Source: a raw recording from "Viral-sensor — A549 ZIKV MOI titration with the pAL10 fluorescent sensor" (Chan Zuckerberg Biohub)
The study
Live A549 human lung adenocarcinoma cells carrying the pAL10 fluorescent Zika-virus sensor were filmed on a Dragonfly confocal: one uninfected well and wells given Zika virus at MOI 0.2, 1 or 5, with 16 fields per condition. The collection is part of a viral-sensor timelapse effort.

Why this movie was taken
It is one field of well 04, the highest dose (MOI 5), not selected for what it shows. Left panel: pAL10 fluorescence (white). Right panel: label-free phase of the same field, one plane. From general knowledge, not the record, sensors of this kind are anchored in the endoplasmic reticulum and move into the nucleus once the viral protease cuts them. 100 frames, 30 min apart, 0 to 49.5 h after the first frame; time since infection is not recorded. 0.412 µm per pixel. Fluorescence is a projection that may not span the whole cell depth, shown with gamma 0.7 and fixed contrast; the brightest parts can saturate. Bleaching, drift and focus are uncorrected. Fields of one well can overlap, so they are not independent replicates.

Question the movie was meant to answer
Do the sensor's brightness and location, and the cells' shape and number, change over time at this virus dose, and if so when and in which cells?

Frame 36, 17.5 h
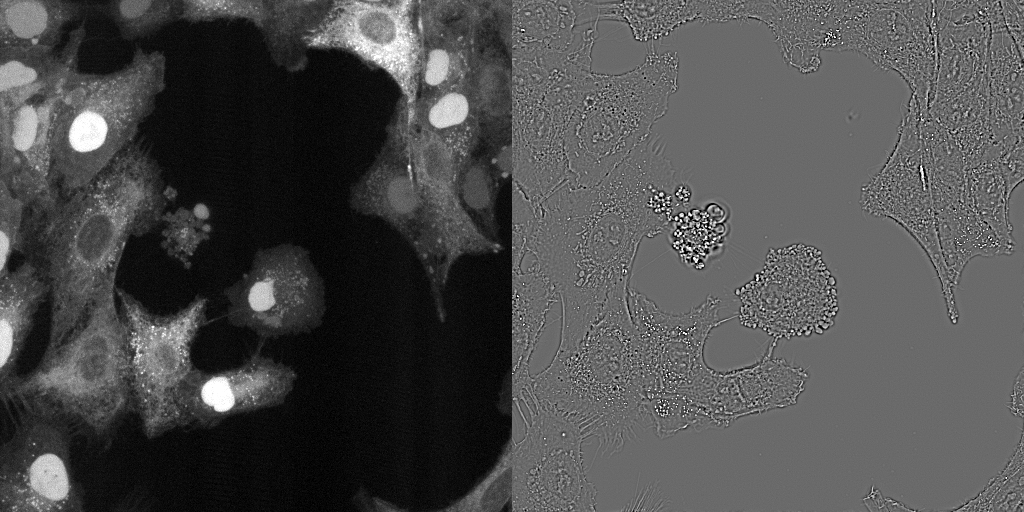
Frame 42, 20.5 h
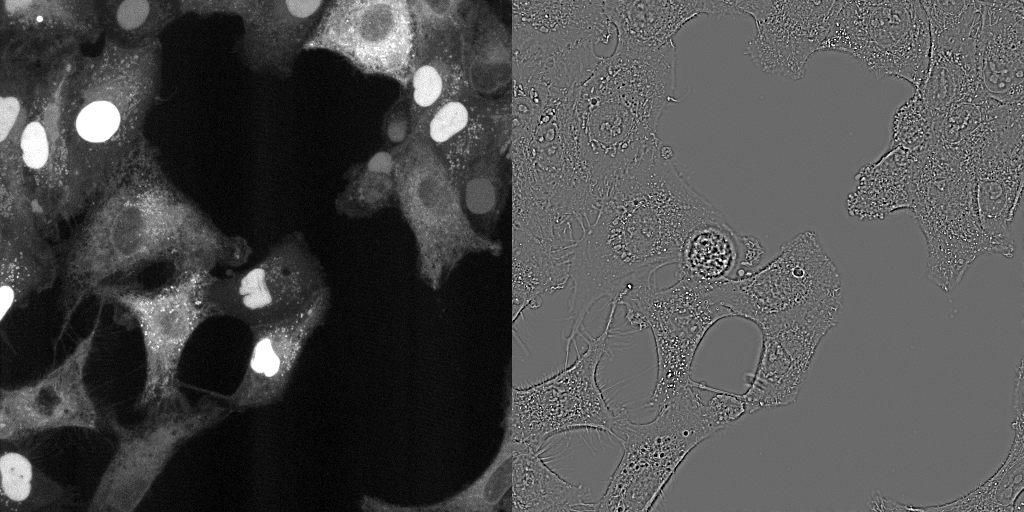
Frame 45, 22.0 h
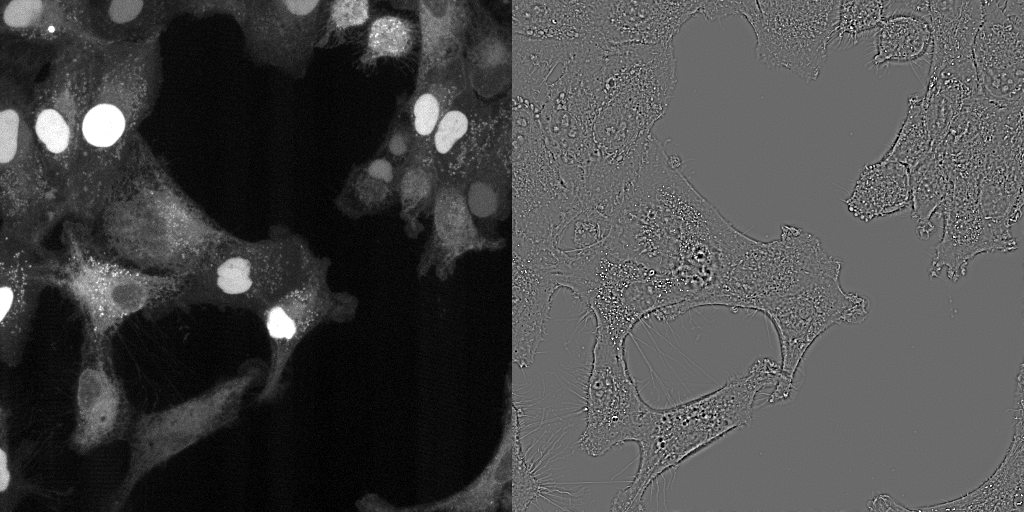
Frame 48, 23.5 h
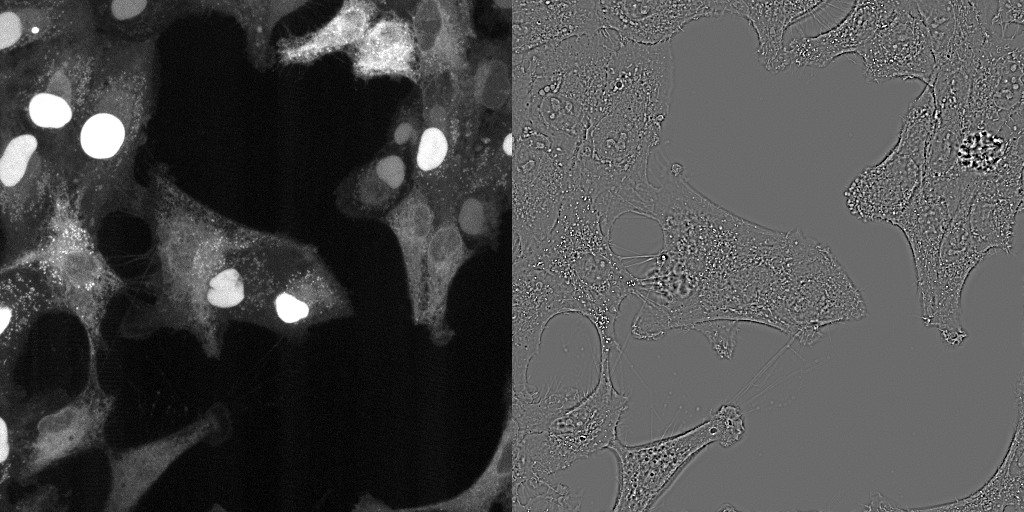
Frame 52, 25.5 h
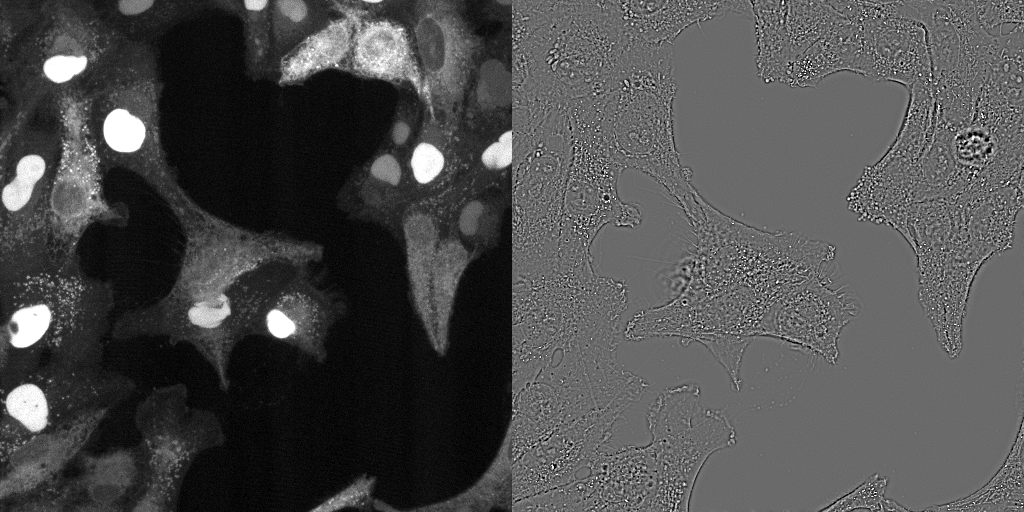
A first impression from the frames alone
The cell that recovered from blebbing appears to be the cell that dies about 16 h later. The notes describe the recovery at 19-20.5 h and the death at 32.5 h as separate events. In the sheets, one distinctive nucleus links them. It is unsaturated, cleft or creased, and moves stepwise toward the left from 20.5 to 32.0 h beside the saturated base-cell nucleus. The cell blebs over its whole surface around 16 h, re-spreads, crawls for hours, then releases its nuclear sensor and fragments at 32.5-33.0 h. This could be a temporary arrest or reversal of a death programme, or purely cortical blebbing followed by an unrelated later death. The repeated creasing between the episodes might mark lasting nuclear lamina or cytoskeletal damage.

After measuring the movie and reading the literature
A blebbing infected cell recovers, then dies later
One cell in a Zika-infected well pulled away from its neighbours, bubbled over its whole edge for about three hours, flattened again, and died about 14 hours later; the film shows both events in one cell but cannot show that the first was a reversed death programme, and other cells make that unlikely.

What cannot be shown comes first. There is no caspase or annexin marker, so reversal of apoptosis is untested, and the full sequence was seen in one cell in six movies.

The first reader was right about identity. The edge cell with the folded, moderately bright nucleus can be followed in every frame from before blebbing to its loss. The automatic track agrees to f62; the last frames rest on viewing. The sensor became nuclear at about 12 h, blebs covered the rim at 16.0-18.5 h, the cell was flat at 19.0 h, and it lost its nuclear sensor and broke up at 32.5-33.0 h.

The death-programme reading is unlikely. Four whole-rim blebbing events were found, all in the MOI 5 well. Three recovered: this cell, a sensor-negative pair, and a sensor-positive cell still alive about 22 h later. The fourth, in 003003, blebbed for about 6 h and died without recovering, so such blebbing can also precede death directly. In the main cell the sensor stayed nuclear and the nucleus did not fragment.

The trigger is open. The main cell was detached while it blebbed and re-spread within one or two frames of re-contact; the sensor-negative pair behaved alike. But isolation is not sufficient. Of about eight visibly detached cells in a screen of all six movies, three blebbed over the whole rim; neither uninfected episode nor the MOI 1 case did. One recovering cell stopped blebbing while still scored as isolated. Contact loss, virus-induced contractility, or both would fit, and contraction and detachment start too close together for 30 min frames.

The later death needs no special cause. With a similar Zika reporter in A549, more than half of infected cells died within 16 h of translocation and about 80% within 40 h (PMC5850402); this one died at about 20.5 h. Two neighbours without whole-rim blebbing died within about 3.5 h of it.

The folds are not a mark left by blebbing: the nucleus was indented 1.5 h earlier, and irregular nuclei are common in two other fields, though less so in this one. The projection may exaggerate the dip in nuclear size during blebbing, but not the sequence, which is in single-plane phase.

Reversible contraction and blebbing is known in vaccinia-infected cells (PMC6249643). What is left as new is one linked history in a Zika-infected well; the record has no paper. A caspase reporter, and counts of detached infected and uninfected cells at faster sampling, would settle it.

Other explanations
1. Reversal of executed apoptosis: about 8%. For: shrinkage, blebbing, later death; the 003003 cell shows that similar blebbing can precede death directly. Against: cell stays flat and attached, nucleus does not fragment, sensor stays nuclear, same blebbing in a sensor-negative pair. Not testable without a caspase marker.
2. Virus-induced contractility as the trigger, with or without contact loss: about 40%; it overlaps the best explanation, since it is also non-apoptotic. For: all 3 blebbing isolated objects were in the MOI 5 well; isolated uninfected and MOI 1 cells did not bleb. Against: the 001001 pair was sensor-negative, although it may already have been infected; very small counts.
3. Blebbing damages the nucleus and causes later death: under 5%. Against: indentation precedes blebbing by 1.5 h; among bright nuclei, solidity below 0.95 in 10/17 and 11/21 (001001), 9/15 and 7/16 (002002); one recovered cell survived about 22 h. Partly for: in the main field only 2/8 and 3/11 nuclei were this irregular.
4. Wrong cell tracked: about 2%.
5. Focus or drift artefact: under 1%.

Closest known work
NEAREST, opened at passages: PMC6249643, live imaging of virus-infected HeLa; vaccinia-infected cells bleb, shrink and recover volume, read as a contractile cortex. Same: reversible contraction and blebbing during infection. Differs: vaccinia, population-level blebbing, no later fate of the same cell.
PMC5850402 (opened at passages): Zika protease NLS-GFP reporter in A549, live, with time from translocation to death. Same cells and kind of sensor; passages read do not mention blebbing recovery.
PMC5655817 (opened at passages): anastasis review; recovery from blebbing with caspase activation after toxin removal. Here no caspase evidence and no removal.
PMC5425256 (abstract only): vaccinia F11 and RhoC-ROCK contraction; says blebbing is common in viral cytopathic effect.
PMC13288479 (searched by word, no match for nuclear shape or blebbing; abstract): one-sided Zika replication vesicles in A549, a lead for indented nuclei.
LEFT AS NEW: single-cell linkage of a reversible blebbing episode and a later death in a Zika-infected well, n = 1.

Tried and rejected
The phase-patch detector was not specific (97 tracks in the main movie); its counts are not used. The isolation screen found the three blebbing isolated cells but also many cells in contact with dim neighbours, and excludes objects at the image border (so it misses the 001001 cell of f52-54); only the tiles, judged by eye, are used. It went against my first claim that isolation is a sufficient trigger, and I lowered that claim. The automatic nucleus track fails from f63. Literature searches found no report of transient blebbing in flavivirus infection, which is not proof of absence.

